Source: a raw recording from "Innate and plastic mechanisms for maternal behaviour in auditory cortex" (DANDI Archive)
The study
Isolated mouse pups emit ultrasonic distress calls, and virgin females can learn to retrieve them while co-housed with a mother and litter. The authors imaged calcium in excitatory or inhibitory auditory cortex neurons of female mice during tones, recorded pup calls and calls morphed in tempo, to ask how much sensitivity to calls is innate and how experience and oxytocin shape it.

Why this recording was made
It is one of many, in a series following the same animals from naive baseline through co-housing, with retrieval tested every 12 h. Here virgin female NV25 (C57BL/6) was imaged 24 h after her first retrieval, in vivo, by two-photon microscopy of a calcium indicator (type not recorded) in inhibitory neurons; a cell brightens as calcium rises with firing. Prototypical calls (most common inter-syllable interval; file label 61f, j4a, js1) were played, but sound times are not stored. One grey panel, scale unknown, possibly rotated or mirrored. The clip runs 0 to 59.14 s (232 frames, 3.9 per second), taken from raw frames 476-709 of 1220. A 3-frame running mean (0.8 s) and slight smoothing blur fast events; contrast is fixed; motion and bleaching are uncorrected. The excerpt was not chosen for content and may be uneventful.

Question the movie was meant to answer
Do inhibitory neurons in the field change brightness during the recording, which ones and when, and are any changes shared between cells or explained by movement of the image?

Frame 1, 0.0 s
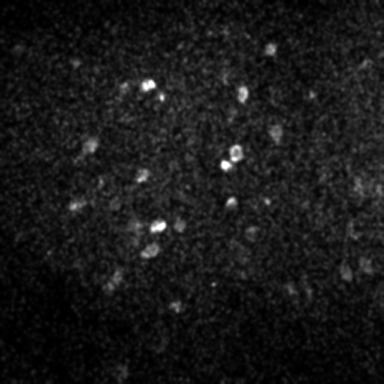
This is a sparse network of inhibitory neurons in the auditory cortex of a living female mouse, 24 h after she first retrieved a pup. In mouse cortex such cells are a minority, mostly GABAergic, and include parvalbumin, somatostatin and VIP types that this label cannot separate. Sound-driven excitation makes them fire, calcium enters through voltage-gated channels, and the GABA they release restrains nearby excitatory cells and sharpens their timing. That timing matters for calls whose syllables repeat at a characteristic tempo. Prototypical calls test whether these cells respond, and comparison with her earlier sessions could show whether experience and oxytocin have shifted that inhibition.

About two dozen somata stand apart in dim tissue, as expected for a sparse population. One central neuron and another nearer the top show a bright rim around a darker centre, which fits indicator in the cytoplasm and excluded from the nucleus, probably a healthy cell. A compact neighbour touching the central ring, and two bright paired or lobed profiles, are brighter and lack a clear dark centre; they could be firing, express more indicator, have it in the nucleus, or be cut differently by the focal plane. One frame cannot separate these, so this is only a baseline.

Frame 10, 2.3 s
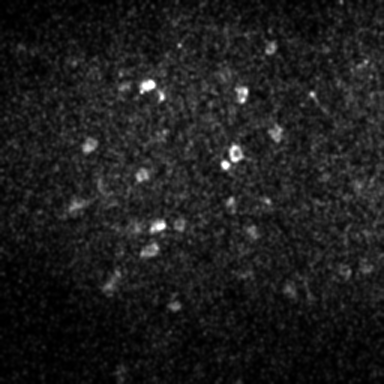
The inhibitory network probably shares a calcium rise here, seen best in the neuropil, the mesh of dendrites and axons between the cell bodies. The neuropil brightens from about 1.3 s and is nearly a third above its resting level by 2.3 s, across most of the field. Its somata do not shift sideways measurably and most keep their outlines, so motion is a poor explanation. A gain in light is also unlikely, because the compact neighbour of the central ring neuron and the upper cell of the lower pair hardly change above their surroundings. In striatal cholinergic interneurons, such neuropil signals reported the cells' collective spiking (PMC6338468); common drive to this network could do the same, though without sound times a call cannot be named as the cause.

A thin process emerges from a small spot at upper right, and the spot and extension beside the upper bright pair strengthen at the same moment, which suits calcium entering neurites. The central ring neuron's rim also brightens. Some depth motion remains likely: two dim neurons, one left of centre and one beside the lower bright pair, come to show a rim around a darker nucleus, and the small soma below the central pair fades by 0.8 to 1.0 s before partly returning with a longer profile.

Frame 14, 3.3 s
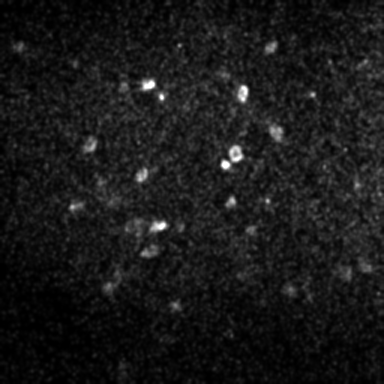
The network's shared neuropil signal now peaks, at about 2.3 to 2.6 s, and falls back to its resting level by 3.3 s, the quick rise and fall expected when neurites fire together and then clear their calcium. The thin process at upper right disappears over the same half second, leaving its spot, and the extension beside the upper bright pair shrinks to a compact spot. Calcium clearance in fine neurites could explain both, although a small depth shift could too.

The somata vary more than the neuropil. The neuron near the top changes from a lobed profile to a clean rim around its nucleus, as at the start, which clearance alone would not do. The two dim cells flanking the lower bright pair change in opposite directions: the one on the side away from the midline of the field broadens while its counterpart fades. Opposite firing changes are possible, but cells at slightly different depths entering and leaving focus are likelier. The central ring neuron and its compact neighbour stay bright throughout, so neither shows a distinct transient of its own here.

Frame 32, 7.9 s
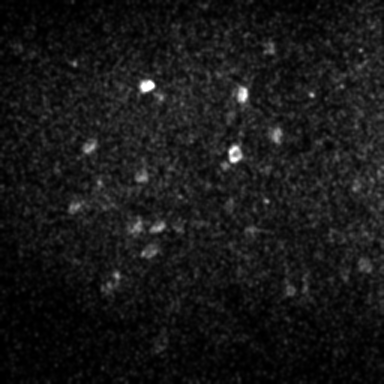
The inhibitory network shows no further strong shared rise; its neuropil stays near rest, with only a slight swell near 6.7 s. A slower depth drift probably carries several somata out of the optical plane. The compact neighbour of the central ring neuron stays bright to about 4.6 s, loses half its signal by 5.6 s and is faint from about 7 s. The small soma below them fades sooner, by about 5 s, and dim cells near the top and bottom of the field also weaken.

Calcium clearance after firing could produce such a decay in the neighbour. However, the touching ring neuron keeps its brightness and dark nucleus, and the neuron near the top dims, then returns by 7.4 to 7.9 s as a more filled profile. Opposite, shape-changing shifts fit different cross-sections better. The neighbour's early compactness was therefore probably a shallow cut through the cell, not evidence of firing.

The upper cell of the lower pair dims later, mostly after 6.4 s, while the upper bright soma looks fuller as its adjoining spot fades. Cell-specific calcium changes remain possible in both.

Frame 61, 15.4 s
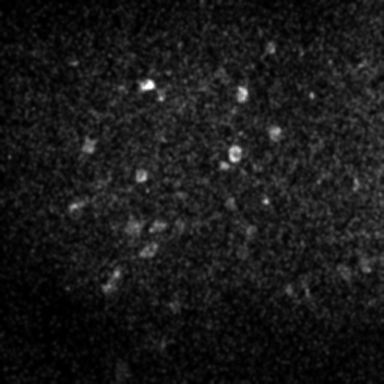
The inhibitory network stays quiet for another 7.5 s: its neuropil swells by less than about a tenth near 10, 14 and 16 s, and most cells fluctuate around a steady level. The compact neighbour of the central ring neuron brightens by 10.5 s, is faint again at 11.8 s, then partly returns by about 13 s and persists weakly, below its opening brightness. Its earlier fading was therefore not lasting. Repeated small depth shifts probably explain this better than one continuous drift, though weak calcium changes in this cell remain possible, since its 10 s rise falls with one of the neuropil swells.

The neuron near the top alternates between a rimmed and a more filled profile, again fitting a changing cut through one soma. The central ring neuron's rim is slightly dimmer by the end around a broader dark nucleus; focus or a small calcium decline could produce this. The brightest upper soma changes little until a slight loss at 15.4 s, but its near-saturated signal could hide modest activity. Without sound times, this quiet cannot be read as failure to respond to calls.

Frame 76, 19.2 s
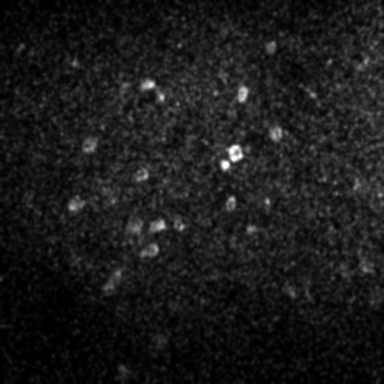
The inhibitory network begins a second shared rise in the last half second, probably a joint entry of calcium into neurites and some somata. Its neuropil is flat to 18.7 s, then climbs to about 17% above rest by 19.2 s with almost no sideways movement of the tissue. The central ring neuron takes part most strongly: its rim dims slightly at 17.9 s, then brightens by about half between 18.4 and 19.2 s, after its neighbour has plateaued. The small soma below the central pair strengthens and shows a rim around a darker nucleus, and the thin process at upper right is visible again, as it was in the shared rise near 2.3 s. Firing in a common network could bring these back together, although the ring's smaller dark nucleus means a new cut may add to its change.

Slower changes before this fit drifting depth better, because they are opposed and not tied to the neuropil. The compact neighbour of the central ring neuron recovers from 15.4 to 17.4 s, then stays bright, while the upper bright soma dims, mainly between 16.6 and 17.4 s, as its adjoining spot strengthens.

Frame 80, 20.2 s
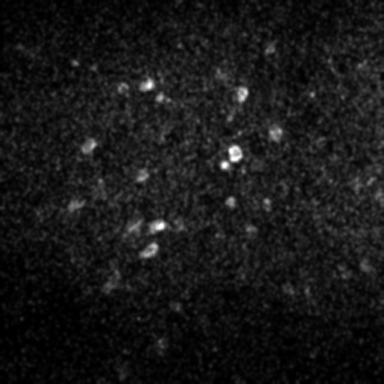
The shared rise in the inhibitory network peaks at about 19.5 s, a little over a fifth above rest, and the neuropil is back to its starting level by 20.2 s. A second brief rise and fall, again with somata nearly still, supports coordinated firing over motion alone. The small soma below the central pair is brightest near 19.7 s, then shrinks to a filled spot, and the process at upper right retracts to a spot as the neuropil clears.

Other cells lag. A dim cell beside the upper bright soma brightens and comes to show a rim around a darker nucleus by 20.2 s, and faint neurites appear between the central ring neuron and the neuron near the top. The lower bright pair gains signal mainly from 19.2 to 20.2 s, the upper cell becoming brighter on one side. Later firing or slower calcium in thicker somata could do this, but the changed outlines mean focus also contributes.

The central ring neuron peaks with the neuropil and is still bright at 20.2 s, as slower somatic clearance would predict, while its compact neighbour shrinks slightly. A favourable cut through the ring soma remains possible.

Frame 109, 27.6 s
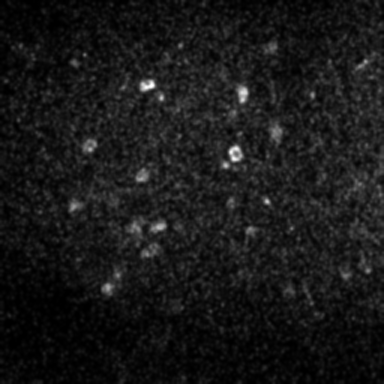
The inhibitory network returns to rest, its neuropil dipping after the 19.5 s event and showing no comparable rise to 27.6 s, while somata drift through the optical plane. The compact neighbour of the central ring neuron stays bright to about 22.5 s, falls to a faint profile by 24.1 s and only partly returns by 27.6 s, repeating its earlier fade. The small soma below them weakens over the first seconds, the rimmed cell beside the upper bright soma is lost, and both lower bright cells dim. Clearance of calcium left by the shared event could contribute early, but the left-hand neuron gains a clear rim while others fade, favouring depth motion.

The central ring neuron falls to its usual level by about 21.4 s, giving its brightening near 19.5 s a full rise and decay; its later fluctuations are smaller. Its profile is more filled at 24.1 s, then its rim is dimmer around a broader nucleus at 25.1 to 26.4 s, and slightly brighter at 27.6 s.

The upper-right process is visible again at times although the compact neighbour remains weak, so one uniform depth shift cannot explain everything. A soma at lower left brightens into a compact spot by about 27.3 s and holds at 27.6 s, with focus or calcium unresolved.

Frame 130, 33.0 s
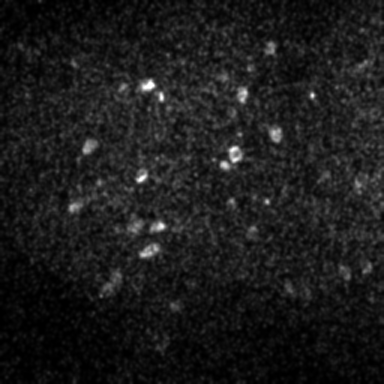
The inhibitory network shows a third shared rise at the end of this interval, probably common calcium entry. The neuropil is level to 32.5 s, then climbs to about a fifth above rest by 33.0 s, with less than a twentieth of a soma's width of sideways movement. Several somata join it: the neuron left of centre gains a bright crescent on one side, the compact neighbour of the central ring neuron roughly doubles, the lower cell of the lower pair brightens, and the spots at upper right and beside the upper bright soma sharpen. The central ring neuron brightens by about a quarter, whereas the neuron near the top barely changes. Common excitatory drive, perhaps from a call, could recruit many but not all of these cells; one-sided and filled profiles suggest that a depth shift also contributes.

Earlier changes are staggered. The lower-left soma loses its compact brightness by 28.7 s and becomes elongated, favouring focus, while the cell beside the central ring gains a rim. The upper cell of the lower pair brightens around 31 s and then stays fairly bright; calcium or focus could explain it.

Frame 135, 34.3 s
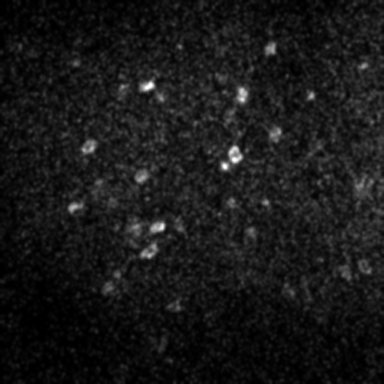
The shared rise in the inhibitory network peaks at about 33.0 to 33.3 s and is over by 33.8 to 34.1 s, so the neuropil completes a brief event like those near 2.4 and 19.5 s. Several cells fall with it, as calcium clearance after a short common burst would predict. The spot beside the upper bright soma is the clearest: it more than doubles by 33.3 s and loses that gain by 34.1 s. The neuron left of centre keeps its bright crescent to 33.3 s, weakens by 33.5 s, and gives way to a dim rim at 33.8 s and a fuller, dim profile by 34.3 s. The lower cell of the lower pair also declines from 33.0 s.

Depth motion probably overlaps this. The left-of-centre signal was one-sided and its loss reveals a different cross-section, and the left-hand neuron goes from filled to rimmed around a dark nucleus by 33.8 s. The compact neighbour of the central ring neuron rises with the neuropil but then stays bright, so sustained calcium or a favourable cut must add to its signal. The staggered somatic courses show unequal participation without undoing the shared neuropil response.

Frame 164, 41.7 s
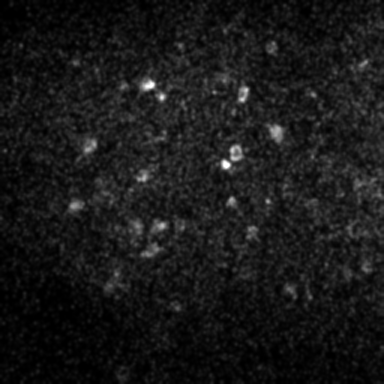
The inhibitory network shows only weak shared rises here, about a tenth above rest in the neuropil near 36.6 and 41.5 s. At the first, the upper bright soma and the central ring neuron brighten too, so modest common firing is possible. The second accompanies the clearest late change: the compact neighbour of the central ring neuron weakens from 36.9 s, is faint at 39.2 to 40.5 s, then becomes sharply bright by 41.7 s. The small soma below the pair strengthens modestly with it, while the central ring neuron's rim has dimmed since 39.2 s. Shared input to two of the cells could contribute, but the neighbour has faded and recovered repeatedly, so a cell near the edge of the optical plane remains the likelier account. Sideways movement totals less than a tenth of a soma's width, too little to explain it; any motion would have to be in depth.

The upper cell of the lower pair peaks near 35.8 s, drops by 36.9 s and flickers before ending dim beside its faded partner. Calcium clearance may contribute, but a dimming soma near the upper edge fits a plane change too. The neuron beside the central ring becomes fuller, so its own calcium rise remains unresolved. The neuron left of centre again shows one-sided profiles without a strong rise, so that profile alone does not mark firing.

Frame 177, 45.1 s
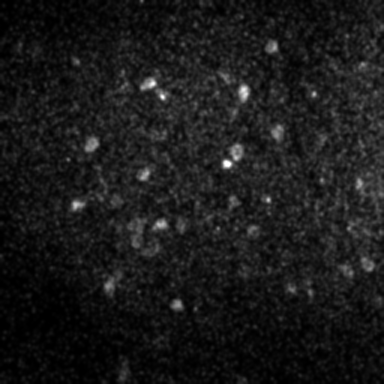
The brain begins to shift sideways late in this interval, and inhibitory cells and neuropil toward the right edge brighten as it does. The displacement starts near 44.5 s and is about a tenth of a soma's width by 45.1 s, when neuropil on that side is about a fifth above its resting level and the central neuropil about half as much. Movement-related firing and a change of plane could both be at work.

Some somata change before the neuropil. A soma near the bottom strengthens from 44.0 s and shows a rim around a dark nucleus at 44.5 s, and somata toward the right edge become clearer from about 44.0 s; one near the upper edge fills in by 45.1 s. Meanwhile the lower cell of the lower pair changes from a filled profile to a thin arc by 44.0 s, and the central ring neuron's rim becomes dimmer and broader from 43.5 s, so depth or tilt must contribute.

The neuron near the top goes from rimmed to filled by 42.2 s, then brightens at 44.5 to 45.1 s. Its own calcium rise is possible, though the lost nuclear outline suggests a different cut. The compact neighbour stays bright while the small soma below it peaks near 44.0 s and fades, so their earlier joint changes do not imply a fixed coupling.

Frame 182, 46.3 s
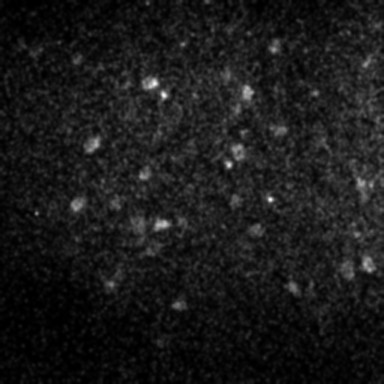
The brain shifts quickly sideways, by about a tenth of a soma's width per half second or more, and the inhibitory neuropil brightens during it. The rise peaks near 45.6 to 45.8 s, about 16% above rest centrally and more than a third toward the right edge, then eases by 46.3 s. Movement or arousal of the mouse could drive both the shift and the firing, but a changed plane could also expose brighter tissue on that side, so calcium is less certain here than in earlier neuropil rises with still somata.

The compact neighbour of the central ring neuron drops sharply between 45.1 and 45.6 s, as the tissue moves fastest, and stays weaker; the neuron near the top dims over the same half second and then becomes lobed. These falls run against the neuropil and probably reflect a new cut, though clearance may contribute. The lower-left and bottom somata shrink or fade, and the left-hand neuron becomes rounder by 45.8 s.

Toward the right edge, one soma spreads into a branched profile by 46.1 to 46.3 s, and the lower pair there becomes fuller. The central ring neuron stays rimmed and gives no sign of sharing in its neighbour's fall.

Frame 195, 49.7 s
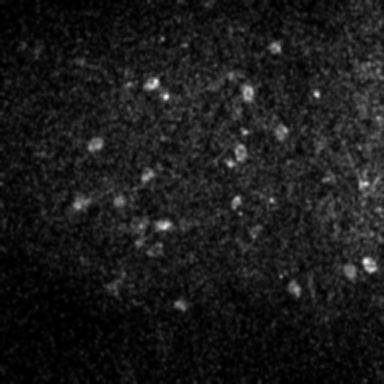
One inhibitory neuron, the outer cell of the pair toward the right edge, brightens more than any other soma here, with probable calcium entry. Its signal above the surroundings roughly doubles between 46.3 and 49.2 s, dipping near 48.1 s, and has begun to fall by 49.7 s. Neuropil on that side stays raised and surges again at 47.9 to 48.4 s and from 49.4 s, while the central neuropil is nearly flat, so any common drive is local or the tissue on that side has moved into better focus. The cell's crescent-like profile leaves room for the latter.

The neuron near the top brightens from 46.3 to a peak at 47.4 s, then fades over about 2 s into a moderate rim around a dark nucleus. That course suits a burst followed by calcium extrusion and buffering, but its size is no greater than this cell's earlier swings, and its outline changes from filled to rimmed. The central ring neuron shows no comparable peak.

The brain continues to shift, adding nearly a tenth of a soma's width by 49.7 s. The small soma below the central pair sharpens by 48.6 s and the upper-right spot strengthens gradually, while another compact spot nearby weakens, fitting a new optical plane.

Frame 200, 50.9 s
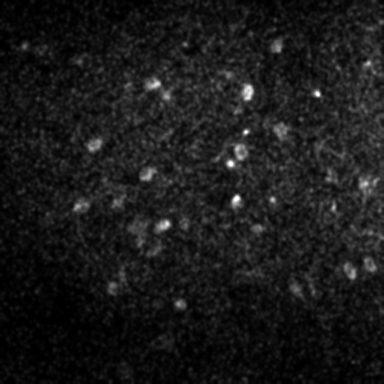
Inhibitory neuropil surges toward the right edge, to more than half above its early level at 49.9 to 50.2 s, and by a fifth near the centre, before easing by 50.9 s. Calcium in a locally driven set of neurites would explain the brief, one-sided rise, although the brain is also near its greatest sideways displacement, so tilt may contribute.

The small inhibitory neuron below the central pair brightens with this surge. Its signal climbs from 49.7 to about 50.4 s and then stays high, mostly at one end of the soma. A burst of firing could fill it with calcium this fast, and the matching neuropil favours that; the disappearance of a tiny spot beside it and the uneven signal show that the cut has changed too. The compact spot at upper right peaks at the same time. The compact neighbour of the central ring neuron strengthens later, from 50.4 to 50.9 s, as a neurite beside the pair becomes clearer.

Toward the right edge, the outer cell of the lower pair loses about half its signal by 50.7 s, as clearance after its earlier rise would do, while its partner changes from filled to rimmed around a dark nucleus. The neuron near the top dims slightly, then brightens around its rim by 50.7 to 50.9 s and may be adding calcium again.

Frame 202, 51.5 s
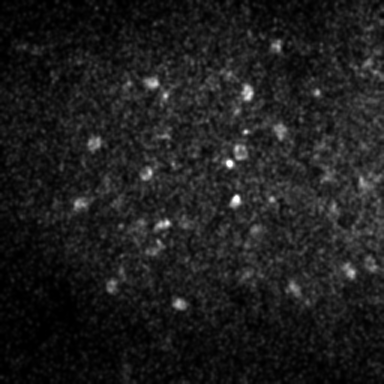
The inhibitory network starts its largest shared rise of the recording so far. Neuropil climbs from about 11% to 31% above rest between 50.9 and 51.5 s, more strongly in the half of the field that holds the bottom soma. Somata there join in: the bottom soma nearly doubles, and the soma between it and the right-edge pair and the lower-left soma also brighten. Rising together with the neuropil, in cells far apart, they suggest common calcium entry.

The brain moves too, its somata shifting together slightly, so part of the change may be a new plane. The neuron left of centre changes from a one-sided profile to a closed rim around a dark nucleus, while the inner cell of the pair toward the right edge goes the other way, from rimmed to filled. The neurite beside the central pair vanishes and a compact spot at upper right dims sharply, against the neuropil.

The small soma below the central pair and the compact neighbour stay bright through this shift. The neuron near the top brightens to 51.2 s, then drops by 51.5 s as its outline becomes notched; clearance could contribute, but the changed shape leaves its calcium rise uncertain.

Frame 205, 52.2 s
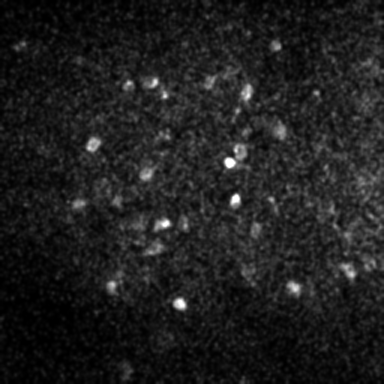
The inhibitory network reaches its strongest shared rise, with neuropil about 40% above rest at 51.7 to 52.0 s and about twice as much gained in the lower half of the field as in the upper. Many somata peak or climb with it, which is best explained by common calcium entry. The bottom soma is more than three times its 50.9 s level by 52.0 to 52.2 s, the soma between it and the right-edge pair triples, and the lower-left and left-hand neurons brighten. The compact neighbour of the central ring neuron grows broader and brighter, mostly by 52.0 s, and the small soma below it strengthens further. A shared excitatory input or a change in arousal could drive them; a call cannot be identified.

The tissue is also moving, which probably adds to some changes. The left-hand neuron gains a clear rim around a dark nucleus while the neuron left of centre loses its own, dim somata flanking the upper bright soma come into view, and the spot just above the central pair fades.

Participation is uneven. The central ring neuron rises only slightly, the neuron near the top stays dim, and the outer cell of the right-edge pair does not rise, so this is neither a uniform response nor a simple change in light.

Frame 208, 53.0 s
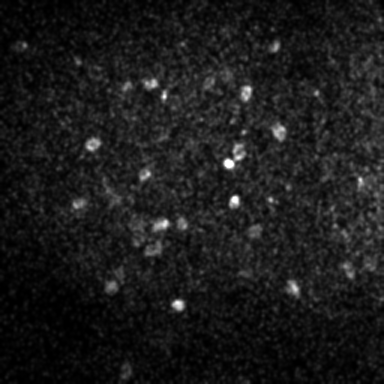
The shared calcium signal now decays: inhibitory neuropil falls from about 34% to 16% above rest between 52.2 and 53.0 s. The bottom soma loses about a fifth of its signal, and the lower-left soma and the inner cell of the right-edge pair fall further. A fall after a common peak, in both neurites and scattered somata, fits calcium extrusion after firing. The soma between the bottom one and the right-edge pair peaks a little later, near 52.5 s, then starts to fall.

Motion is small over this interval, a few hundredths of a soma's width, though depth may still change. The thin process beside the small soma shrinks to a spot by 52.7 s, and the neuron near the top regains a rim around a dark nucleus.

A soma up and to the right of the central ring neuron strengthens from a diffuse profile to a sharper one, mostly by 52.7 s. Its rise against the falling neuropil and its sharpening outline favour focus, with late calcium entry possible. The compact neighbour and small soma remain bright, so their calcium may be clearing more slowly, or the cut through them remains favourable.

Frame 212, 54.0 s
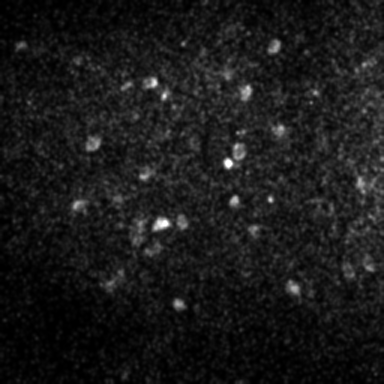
The inhibitory network finishes clearing its large shared rise, the central neuropil falling to within a few percent of rest by 54.0 s. The small neuron below the central pair loses much of the brightness it had held since about 50.4 s, mostly between 53.3 and 54.0 s. The bottom soma falls by nearly half and the lower-left soma also dims, a parallel decline that suits calcium clearance. The small soma's profile shrinks as well, so depth may speed its fall.

The soma up and to the right of the central ring neuron shrinks to a diffuse patch, reversing its sharpening by 53.0 s and supporting the focus reading. The neuron left of centre changes from a rim to a dim one-sided profile, and a faint process near the lower-left soma appears at 53.5 to 53.8 s as that soma loses its rounded outline.

The lower pair runs against this trend: its upper cell brightens steadily and becomes wedge-shaped, and the dim cell beside it peaks at about 53.5 to 53.8 s. Neighbouring cells rising together could share late input, but a new cut would do the same. The central ring neuron gains a cleaner rim without a clear rise, and its compact neighbour stays bright but slightly smaller.

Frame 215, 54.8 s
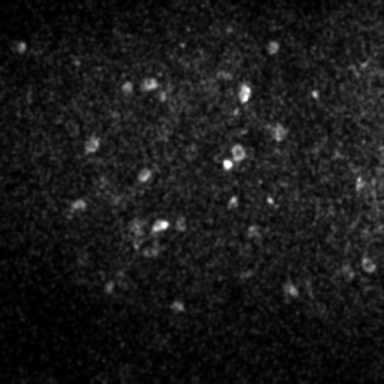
The neuron near the top brightens again, without a neuropil rise, as the rest of the inhibitory network sits near its resting level. Its signal climbs in steps from 54.0 to 54.8 s, as calcium might during renewed firing; similar peaks occurred near 44.5, 47.4 and 51.2 s, so this cell swings repeatedly. However, its profile narrows and elongates, a spot appears just below it, and no decay has been seen, so a new cut through the cell could contribute.

Other cells change cross-section together: the neuron left of centre goes from a one-sided to a closed oval profile, the outer cell of the pair toward the right edge gains a rim around a dark nucleus, and the spot beside the upper bright soma fades. Many somata also shift slightly the same way, confirming motion.

The small soma below the central pair keeps shrinking, and the bottom soma dims to its earlier level, completing the decay from the shared rise near 52 s. The upper cell of the lower pair stops brightening and contracts toward one side, weakening its calcium case. The central ring neuron shows a clearer nucleus without a strong rise, so shared drive is not evident now.

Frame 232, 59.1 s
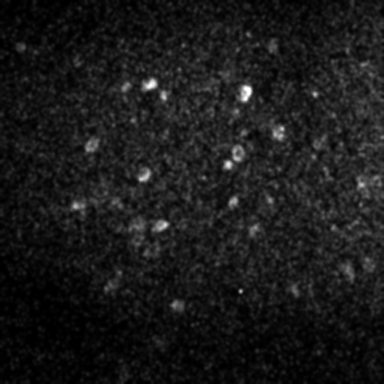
The inhibitory network ends without another large shared rise, though its neuropil is climbing slightly in the last second, mostly toward the right edge. Two compact spots, one at upper right and one beside the small soma, instead double together at about 56.1 s and fade within a second. If they are neurites or small cells with common input, this is a brief local calcium event; a passing plane could also show both. The dim cell beside the upper bright soma brightens more slowly, peaks near 57.6 to 57.9 s and then fades.

The neuron near the top keeps its brightness from 54.8 to 59.1 s and comes to show a thick rim around a darker nucleus. A brief burst should have begun to decay by now, so sustained calcium or a favourable cut is likelier than a short transient.

The compact neighbour of the central ring neuron and the small soma below it dim together around 56.8 to 57.6 s, then partly recover by 59.1 s, while the outer cell of the right-edge pair goes from rimmed to a faint patch, fitting depth or tilt. The upper cell of the lower pair stays bright to 56.8 s, then dims. The neuron left of centre regains its one-sided crescent, so that profile recurs. Response to calls remains untested without sound times.

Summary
Inhibitory neurons restrain and time the firing of excitatory cells in auditory cortex. When sound or internal drive makes them fire, calcium enters and the indicator brightens. Over this minute, the neuropil between about two dozen sparse somata brightened briefly and widely several times: by a fifth to nearly a third at about 2.4, 19.5 and 33.1 s, and by about 40% at 51.7 to 52.0 s. Each lasted one to three seconds. The first three came with almost no sideways movement, so shared calcium in dendrites and axons is the likeliest cause. Smaller rises near 45.6 and 50 s, strongest toward the right edge, and the rise at 52 s came while the brain was displaced.

Some somata joined these events. The central ring neuron rose by more than half at 19.5 s, the spot beside the upper bright soma more than doubled at 33.3 s, and the bottom soma more than tripled at 52 s, with decay over about 2 s. Between events, many somata swapped rimmed, filled and one-sided profiles, which fits small depth shifts. Sideways displacement began near 44.5 s, peaked at 50.9 s at between a quarter and a third of a soma's width, and partly reversed by 59.1 s.

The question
The movie answers this largely. Inhibitory neurons do change brightness, and some changes are shared: compare the neuropil at 1.0, 2.3 and 3.3 s, at 18.7, 19.5 and 20.2 s, and at 32.5, 33.0 and 33.8 s. The best somatic candidates are the central ring neuron at 19.5 s, the bottom soma and its neighbours at 51.2 to 54.0 s, and the outer cell of the right-edge pair at 46.3 to 50.7 s. Neither a uniform change in light nor sideways motion explains the early events, because some somata stay level and positions hold. Undetected depth motion cannot be excluded, and it probably explains many single-cell changes, such as the neighbour's fades. From 44.5 s, motion and calcium are mixed. Responses to calls cannot be judged, because sound times are missing.

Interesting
1. The neuropil reports shared activity more clearly than most somata. In striatal cholinergic interneurons, neuropil signals reflected collective spiking (PMC6338468); the same may hold here. Confidence in shared brightening is high, in calcium as its cause moderate, and in calls as the trigger low. Motion-corrected neuropil traces over all 1220 frames, aligned to sound times and paired with a calcium-independent label, would test it.

2. The compact neighbour repeatedly fades and recovers (faint near 7, 24 and 40 s) while the touching ring neuron usually stays visible. They may fire independently despite contact, or the neighbour may lie near the edge of the focal plane. Confidence in different calcium activity is low. Volumetric imaging, then paired recording, would test both independence and any electrical coupling.

3. The largest shared rise, near 52 s, follows within about a second of the greatest brain displacement. The mouse may have moved or become more aroused; VIP interneurons in auditory cortex are activated during movement (reviewed in PMC6751373). Displacement is certain; behaviour is a guess. Synchronised running, whisking and pupil recordings would test it.

